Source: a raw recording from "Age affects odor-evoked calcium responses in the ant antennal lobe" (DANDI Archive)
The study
The authors image odour-evoked calcium signals in the antennal lobe of living clonal raider ants (Ooceraea biroi), asking whether odour coding differs between young, nurse-like ants (about two weeks old) and older, forager-like ants (about two months old). Ants received five general odorants, two alarm pheromones (3% or 48%), or paraffin oil solvent.

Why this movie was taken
It is one solvent control of many recordings: a 60-day-old worker given paraffin oil alone, triggered from 2.4 to 7.4 s. GCaMP6s (brighter when calcium rises) is expressed in Orco-positive olfactory sensory neurons, whose axons end in the glomeruli. Right antennal lobe, two-photon; up is lateral, right is anterior, though the picture may be rotated or mirrored. Top row: mean of 4 planes 25-70 µm deep; bottom row: mean of 4 planes 85-130 µm deep. Left: fluorescence, contrast set per row. Right: dF/F against the first 3 volumes (dark grey none, brighter a rise, black a fall). 40 volumes, 1.21 s apart, 0 to 47.18 s; 0.385 µm per pixel. Only 8 of 33 planes are used, so other glomeruli are missed. Planes are aligned in x and y only; depth shifts can cause flicker or mottling, and bleaching slow dimming; neither is corrected.

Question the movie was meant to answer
Does fluorescence in the antennal lobe change during or after the solvent stimulus, and if so where and when, and could movement or bleaching account for it?

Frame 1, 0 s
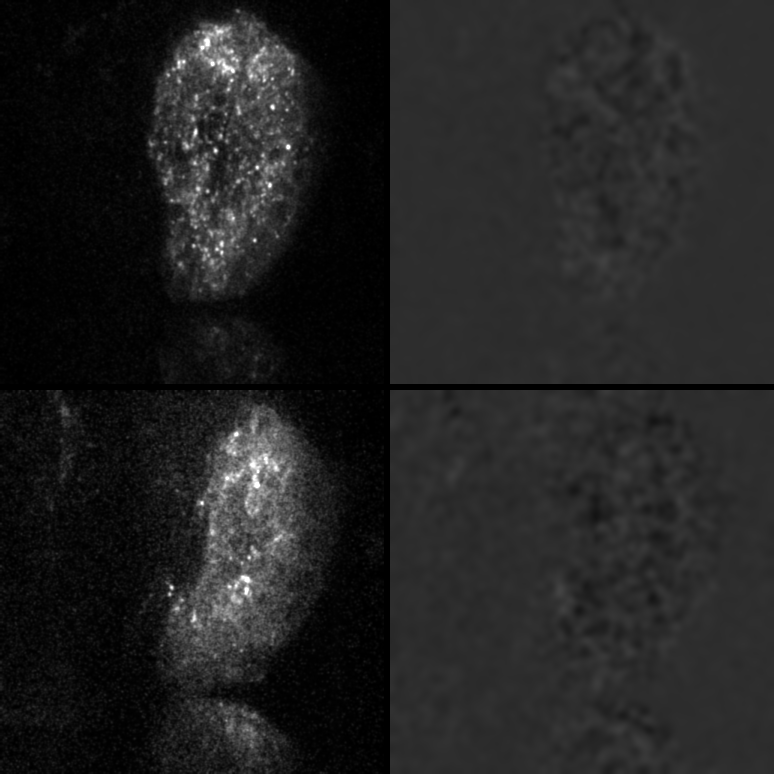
The antennal lobe, the ant's first olfactory relay, is at rest before the stimulus. Sensory neurons in the antenna that carry Orco, the shared co-receptor of insect odorant receptors, send their axons here. In ants, neurons using the same receptor generally converge on one glomerulus, where they contact projection neurons and local interneurons. Spikes reaching the terminals open calcium channels and drive transmitter release, so GCaMP6s reports the lobe's sensory input, not its output. An odour should therefore raise calcium in particular glomeruli.

Paraffin oil is nearly odourless, so this trial asks what the lobe does when airflow or trace contaminants are the only likely drive.

Resting GCaMP6s already outlines the lobe at both depths, with dense bright puncta in the shallow planes and more diffuse signal in the deep ones. The puncta are probably axonal swellings or indicator-rich clusters; brightness alone cannot separate high expression from high calcium. A second labelled body beyond the medial edge is probably the opposite lobe. No glomerulus-shaped patch stands out in dF/F, only fine mottling, slightly stronger at depth. This volume is part of its own baseline, so near-zero dF/F is expected, and the mottling indicates the noise that any response must exceed.

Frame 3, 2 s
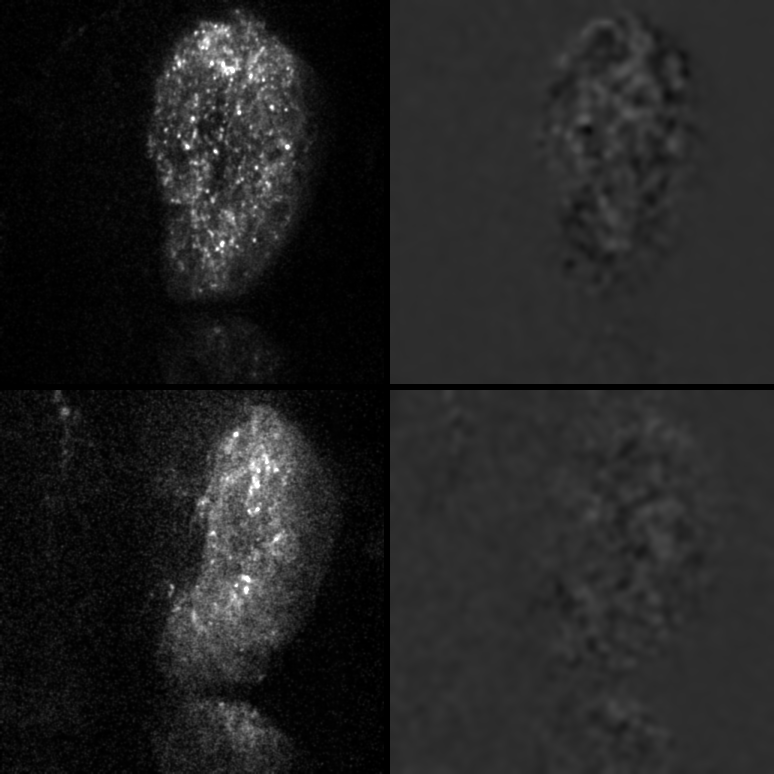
The sensory terminals show no clear odour-like calcium response as the solvent trigger arrives. This volume falls almost exactly at trigger onset, so vapour has had little or no time to reach the antenna and recruit receptor neurons.

What changes is the tissue's position. In the shallow planes some axonal puncta fade while others sharpen, and dF/F breaks into small, adjacent rises and falls across the lobe. Calcium entry driven by one receptor type should instead fill a glomerulus coherently, so a slight depth shift, perhaps from muscle, gut or haemolymph movement, is more likely; scattered spontaneous firing could contribute. A faint, broader rise near the deep lobe's anterior edge is no stronger than the mottling and needs to persist to count.

The mottling is now stronger in the shallow planes, so the first volume underestimated the noise there. This volume also still belongs to the baseline, which ties its rises to falls in the previous two.

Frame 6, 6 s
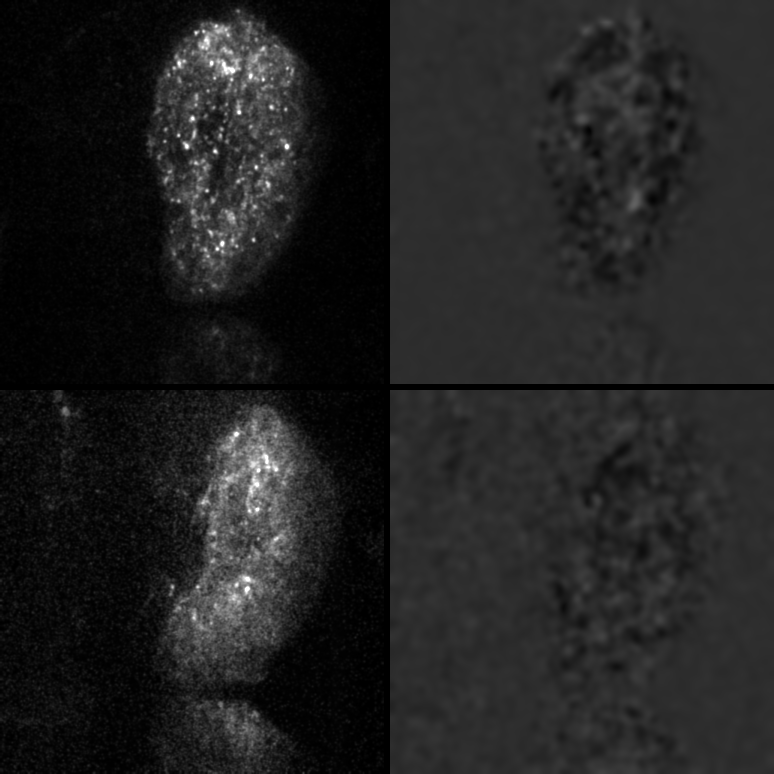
The sensory terminals show no sustained glomerulus-sized calcium response, although the solvent trigger has now been on for almost 4 s. The deep lobe brightens briefly: a faint rise spreads across its medial half at about 4 s, then breaks into several roughly glomerulus-sized patches at 5 s, including some near the anterior edge where I noted a rise at 2 s. Nearly all of these have faded by 6 s.

Brief input from airflow or trace contaminants cannot be excluded, but continued receptor drive should outlast one volume, and GCaMP6s usually decays slowly. The patches also sit among equally strong falls, so tissue moving in and out of the imaged depths is more likely.

In the shallow lobe, falls gather along the flanks by 5 s while the core stays closer to baseline, then ease a little at 6 s. Bleaching should dim more evenly and should not ease, so this rim suggests a depth shift. One small rise in the medial half of the shallow core behaves differently: it is weak at 4 s, about 15% at 5 s and about 24% at 6 s, growing while its surroundings calm down. It is only about 8 by 5 µm and lies beside a fall of similar depth, so a cluster of axonal puncta shifting focus is likely, but its timing makes it a candidate for local input.

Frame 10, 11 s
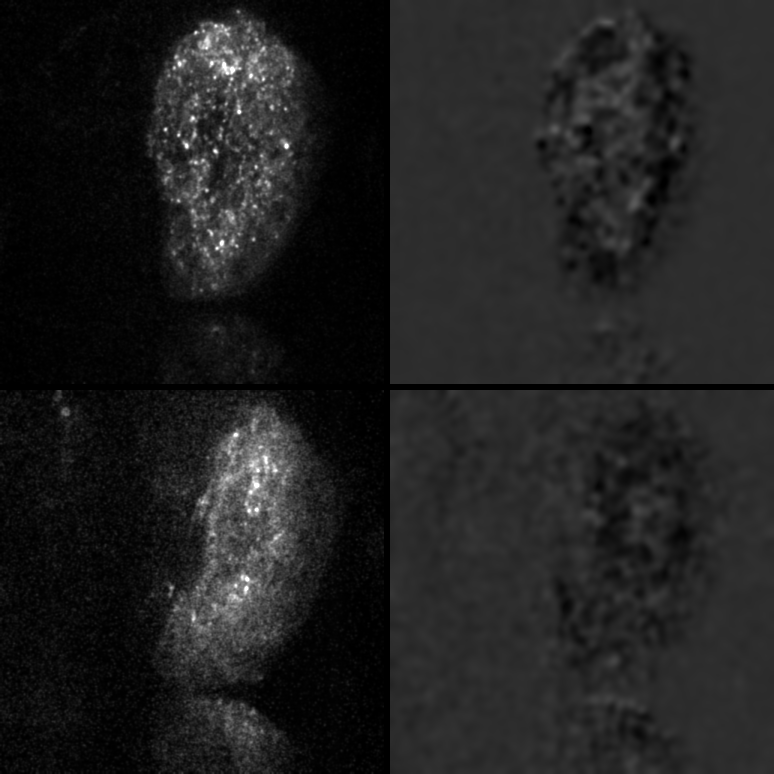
The shallow lobe probably makes its first abrupt shift at about 7 s, just as the solvent ends, and the sensory terminals show no glomerulus-sized calcium rise then or as an offset response by 11 s. Within one volume, rises spread through the lateral half and core, falls deepen along both flanks, and a bright anterior punctum stretches. The mosaic is a stronger version of the pattern present since 2 to 4 s, and it relaxes over the next two volumes. Receptor input should fill particular glomeruli rather than scale rises and falls together across the lobe.

The small rise I flagged in the shallow medial core is less easily dismissed. It holds at about 23 to 24% from 6 to 8 s, whether the flanking falls are weak at 6 s or deep at 7 s, then declines to 14% at 10 s and 19% at 11 s. It therefore does not simply follow the lobe-wide shift. It remains smaller than a typical glomerulus and keeps a fall beside it, so a local change of focus is likelier, but weak input or spontaneous firing in those terminals is possible.

The opposite lobe supports movement: from 7 s its near edge in the deep planes gains a thin rise backed by falls, clearest at 10 s, as expected if the two lobes shift relative to each other. Falls increasingly dominate the deep right lobe. Bleaching may contribute, but their patchiness points mainly to depth change; reduced resting calcium cannot be excluded.

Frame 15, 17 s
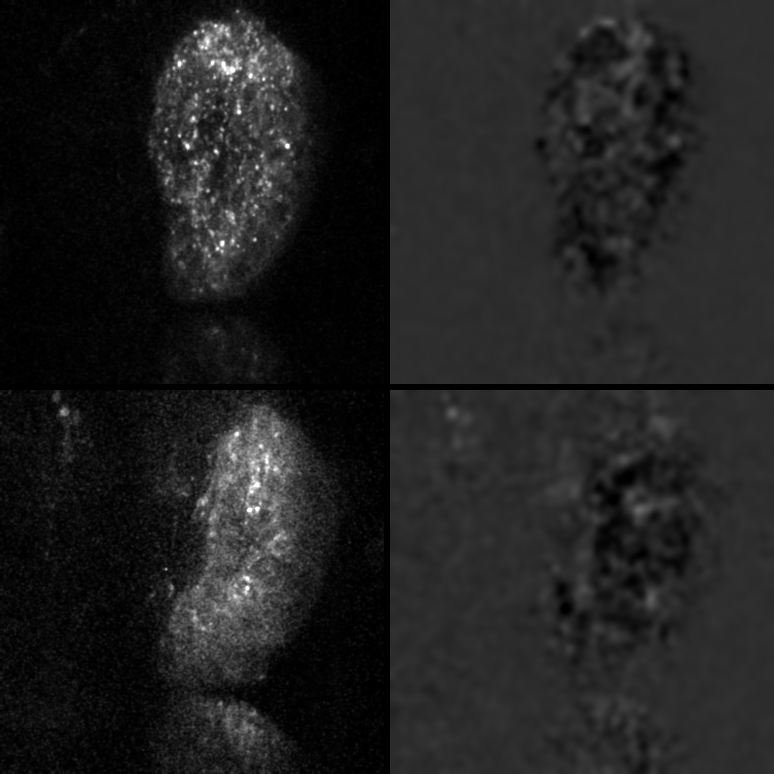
The sensory terminals still show no clear solvent response, though the deep lobe now has one local rise that lasts. It lies among bright axonal puncta in the lateral half, is faint at 11 s, distinct by 12 s, and persists to 17 s as it sharpens and extends anteriorly. Lasting several volumes makes it a better candidate for receptor input than the earlier flickers, but it starts about 4 s after solvent offset, late for vapour-driven firing.

Tissue movement explains more of the pattern. Falls deepen around the rise, and a dark spot strengthens at the posteromedial edge. By 16 to 17 s a small body outside the lobe, on its posterolateral side, also brightens, which lobe input would not explain, while faint rises appear at the deep lobe's lateral tip and in its medial half. A slow depth drift is therefore likely, with weak spontaneous terminal activity possible.

The shallow lobe calms, keeping its dim flanks, and gains no new glomerulus-like rise. The small rise in its medial core, present since about 5 s, still stands near 15% at 15 s but is almost gone by 17 s. A gradual fade after the solvent would suit calcium clearing from a few terminals, but slow drift carrying the same puncta out of focus would look alike.

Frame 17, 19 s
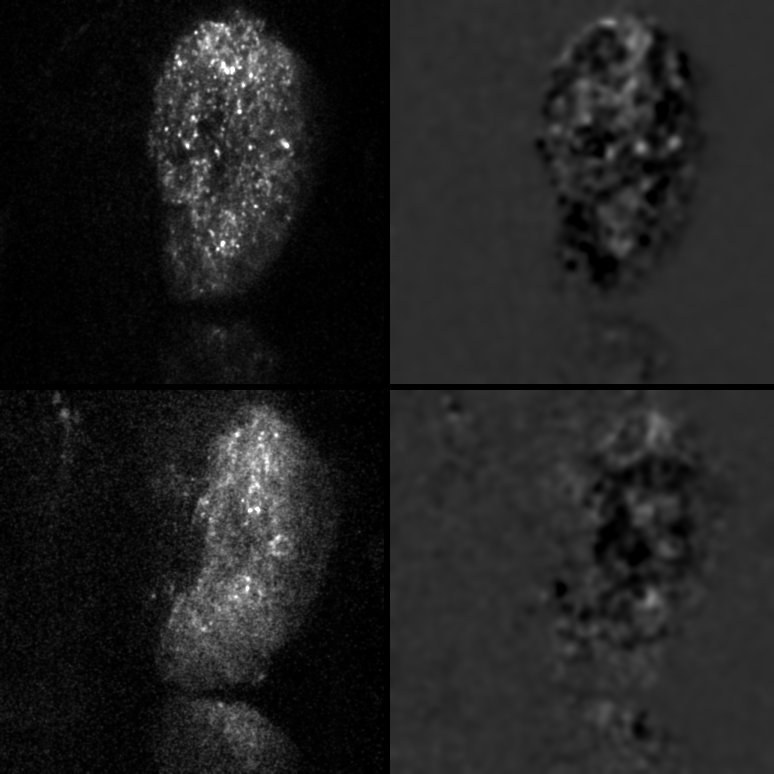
The lobe probably shifts abruptly between 18 and 19 s, about 12 s after the solvent ended, and the sensory terminals still show no clear odour-like response. Little changes by 18 s, but one volume later rises and falls strengthen together at both depths. In the shallow lobe, the mosaic is nearly the same as the one that flashed up at 7 s: the same parts of the core brighten, the same flanks darken, and the same anterior punctum stretches. Its return long after the solvent shows that the 7 s pattern needed no vapour, and favours the tissue revisiting the same displaced position.

The deep lobe brightens strongly at its lateral tip and in the medial patch that was faint at 17 s, while falls deepen between them. A ring of axonal puncta also comes into view on its anterior side, perhaps outlining a glomerulus entering the imaged depths. The medial and anterior sites also brightened briefly at 4 to 5 s, so those early flickers were probably displacement too.

The small body outside the lobe turns largely from a rise to a fall in the same step, which favours movement over receptor input. So the slow drift I proposed at 17 s now probably has a faster displacement on top. The lasting deep rise remains but is broken up, weakening its case as one glomerulus's input; spontaneous firing is still possible.

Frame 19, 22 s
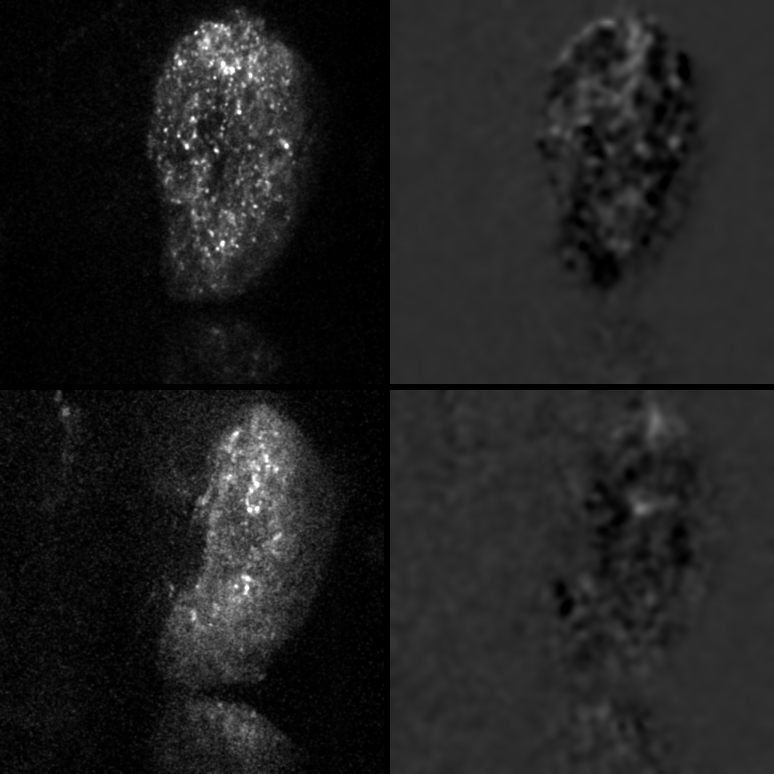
The lobe appears to move partway back toward its earlier position, and the sensory terminals still show no odour-like response about 15 s after the solvent ended. At 21 s the deep lobe keeps most of its displaced pattern. By 22 s the medial rise has nearly gone, the deep falls between patches have become shallower, and the ring of axonal puncta has collapsed to a short streak. Calcium clearance with GCaMP6s decay could fade a rise, but would not also restore neighbouring falls and make the ring disappear, so a reversible depth shift fits better. The small body outside the lobe also returns close to baseline.

The return is incomplete: the lateral tip stays bright and the posteromedial dark spot persists, probably from the slower drift. The rise among bright puncta in the deep lateral half, present since about 12 s, is compact again, so weak spontaneous input there remains possible. The shallow lobe's contrasts ease only slightly.

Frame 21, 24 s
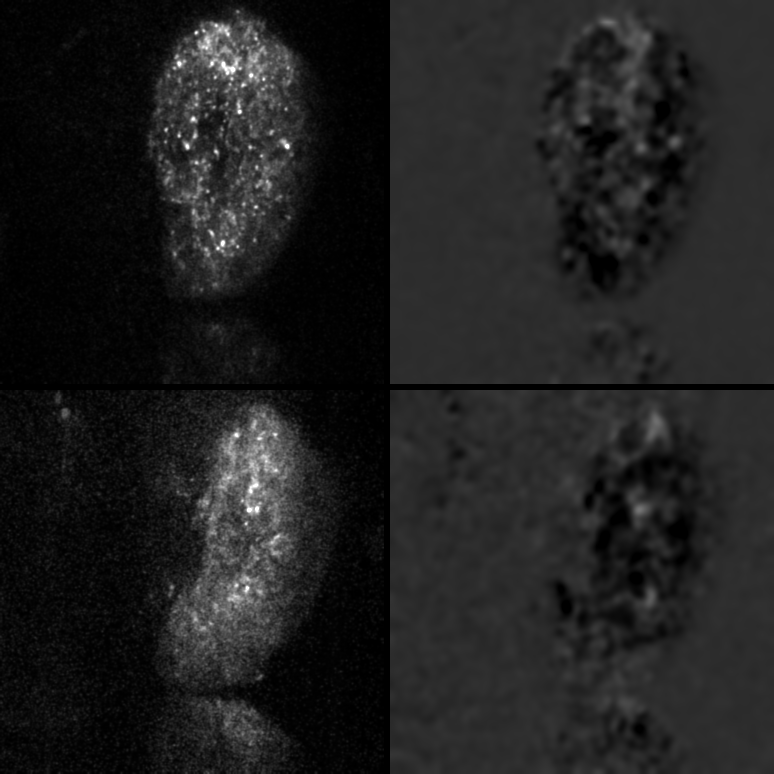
The right lobe appears to shift again, reversing most of the partial return I described at 22 s, and the sensory terminals still show no odour-like response about 16 s after the solvent ended. Deep falls spread and darken at 23 s and stay strong at 24 s, while a small medial rise reappears beside a fall. The small body outside the lobe darkens again, and falls grow in the opposite lobe, so the change is not confined to particular glomeruli.

This resembles the displaced pattern of 19 to 21 s, and its recurrence favours repeated tissue movement, perhaps from muscle, gut or haemolymph pumping. Bleaching cannot explain falls that ease and return. The lasting deep lateral rise survives but loses its compact shape as the lobe shifts, so weak spontaneous input there remains possible but is poorly supported. In the shallow lobe, the dark gap among the axonal puncta widens with deeper central falls, without a new glomerulus-like rise.

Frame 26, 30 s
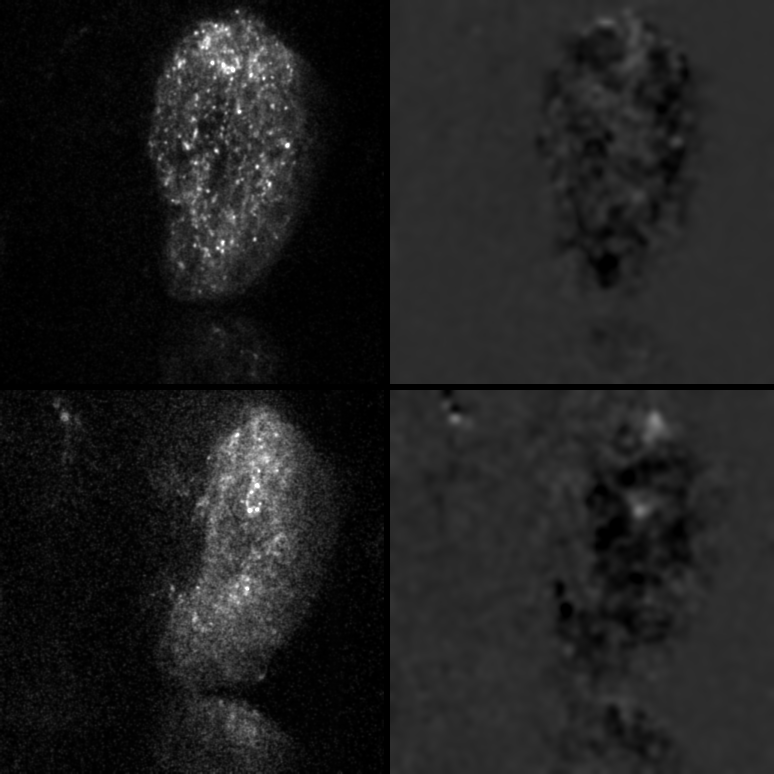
The shallow part of the right lobe relaxes toward its earlier position while the deep part does not, and the sensory terminals still show no odour-like response about 23 s after the solvent ended. From 24 to 30 s the shallow falls and scattered rises both weaken, which bleaching cannot explain. In the deep lobe, falls stay as widespread at 30 s as at 24 s, darkest at 28 s, so the two depths do not move as one block.

At 25 s the opposite lobe's near edge gains a thin rise backed by falls, a sign that the two lobes have shifted relative to each other, while the deep medial rise strengthens to about 35%. That rise then comes and goes between volumes: nearly gone at 28 s, back at about 20% at 29 s and absent at 30 s, as the streak of axonal puncta on the anterior side fades. On-and-off changes this quick suit tissue crossing the imaged depths better than slow GCaMP6s decay. By 30 s the small body outside the lobe shows a paired fall and rise, which points to displacement.

Two deep rises outlast these shifts: the lateral tip and the patch among bright puncta, compact again by 28 to 30 s. The puncta there now resolve into a loop-like cluster, so slow drift bringing labelled axons into the imaged depths is likely. Weak spontaneous input remains possible, but nothing ties it to the solvent.

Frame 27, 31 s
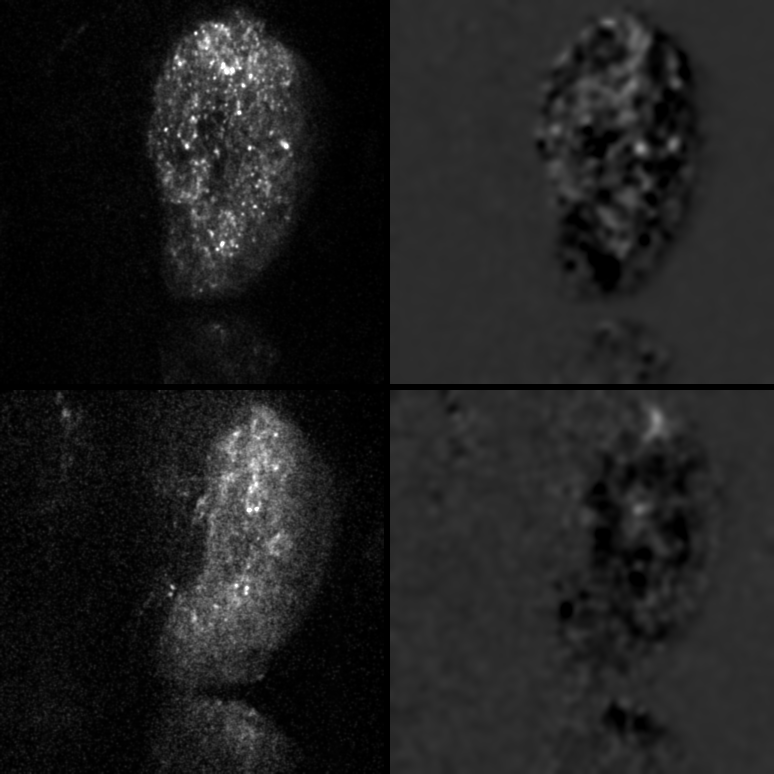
The right lobe probably jolts again within one volume, and its sensory terminals still show no odour-like response about 24 s after the solvent ended. This time the shallow lobe changes most. Small rises spread through its core beside deepening falls, the dark spot at its medial end enlarges, and the anterior punctum stretches as it did at 7 and 19 s. The whole mosaic closely repeats those two earlier ones, so the lobe seems to return to one displaced position, with or without solvent. Receptor input should fill particular glomeruli, whereas this pattern spans the whole lobe and reaches the opposite one, as expected if axonal puncta move in and out of the imaged planes.

The deep lobe changes less in the same step: the ring of axonal puncta on its anterior side partly re-forms, and the small body outside loses its paired rise and fall. The deep lateral patch shrinks by about a third as its loop-like cluster becomes less distinct, but its peak barely drops. Calcium decay could contribute, but the coincidence favours some depth dependence and weakens the case for spontaneous input there. The lateral-tip rise persists, probably through slow drift.

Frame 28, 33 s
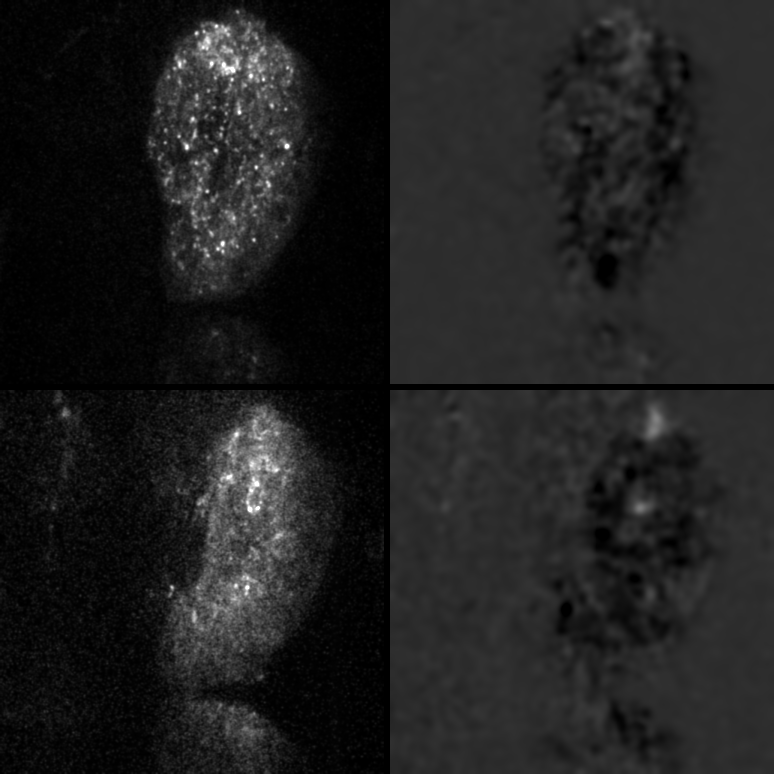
The right lobe settles back within one volume, and its sensory terminals still show no odour-like response about 25 s after the solvent ended. In the shallow lobe, the fine mosaic of rises and falls from 31 s largely collapses, and the stretched anterior punctum becomes compact again. Calcium clearance could dim the rises, but it would not also refill the neighbouring falls or restore a punctum's shape, so a brief, reversible displacement fits better.

The deep lobe returns in the same step. The ring of axonal puncta on its anterior side breaks down to a faint streak, while the loop-like cluster resolves again and its lateral dF/F patch becomes compact and slightly brighter. That patch has now weakened and recovered along with the loop's visibility, further evidence that it depends on depth more than on spontaneous input.

What does not reverse is the shallow flanking falls, a smaller dark spot at the medial end, and the deep lateral-tip rise. Slow drift probably sustains these, with bleaching possibly adding to the falls.

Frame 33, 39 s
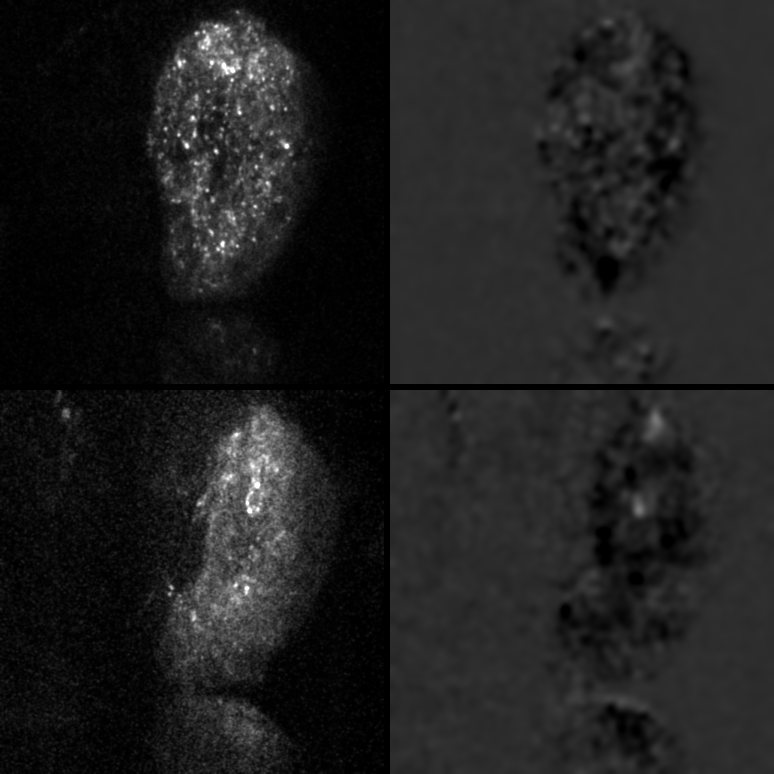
The right lobe keeps shifting in partly reversible steps, and its sensory terminals still show no odour-like response about 31 s after the solvent ended. Deep falls darken and merge by 35 s, when the opposite lobe's near edge gains a rise backed by falls, again pointing to relative movement. The deep falls then ease by 38 s, which bleaching cannot explain.

The larger change is in the shallow lobe. At 36 to 38 s its mosaic almost disappears: rises vanish, the flank falls and medial dark spot shrink, and the axonal puncta regain nearly their arrangement at 0 s. What is left is a fairly even dimming of about 8%. With displacement largely undone, this is the clearest view so far of a loss that bleaching or lower resting calcium could produce. At 39 s the mosaic and dark spot return with little change at depth, so the tissue may tilt or deform rather than move as one block.

The deep lateral patch survives the 35 s shift, so it depends less on these quick movements than I suggested at 33 s. Its loop-like cluster now resolves as a clearer ring, which favours slow drift bringing labelled axons into focus. Weak spontaneous input cannot be excluded. The lateral-tip rise also persists.

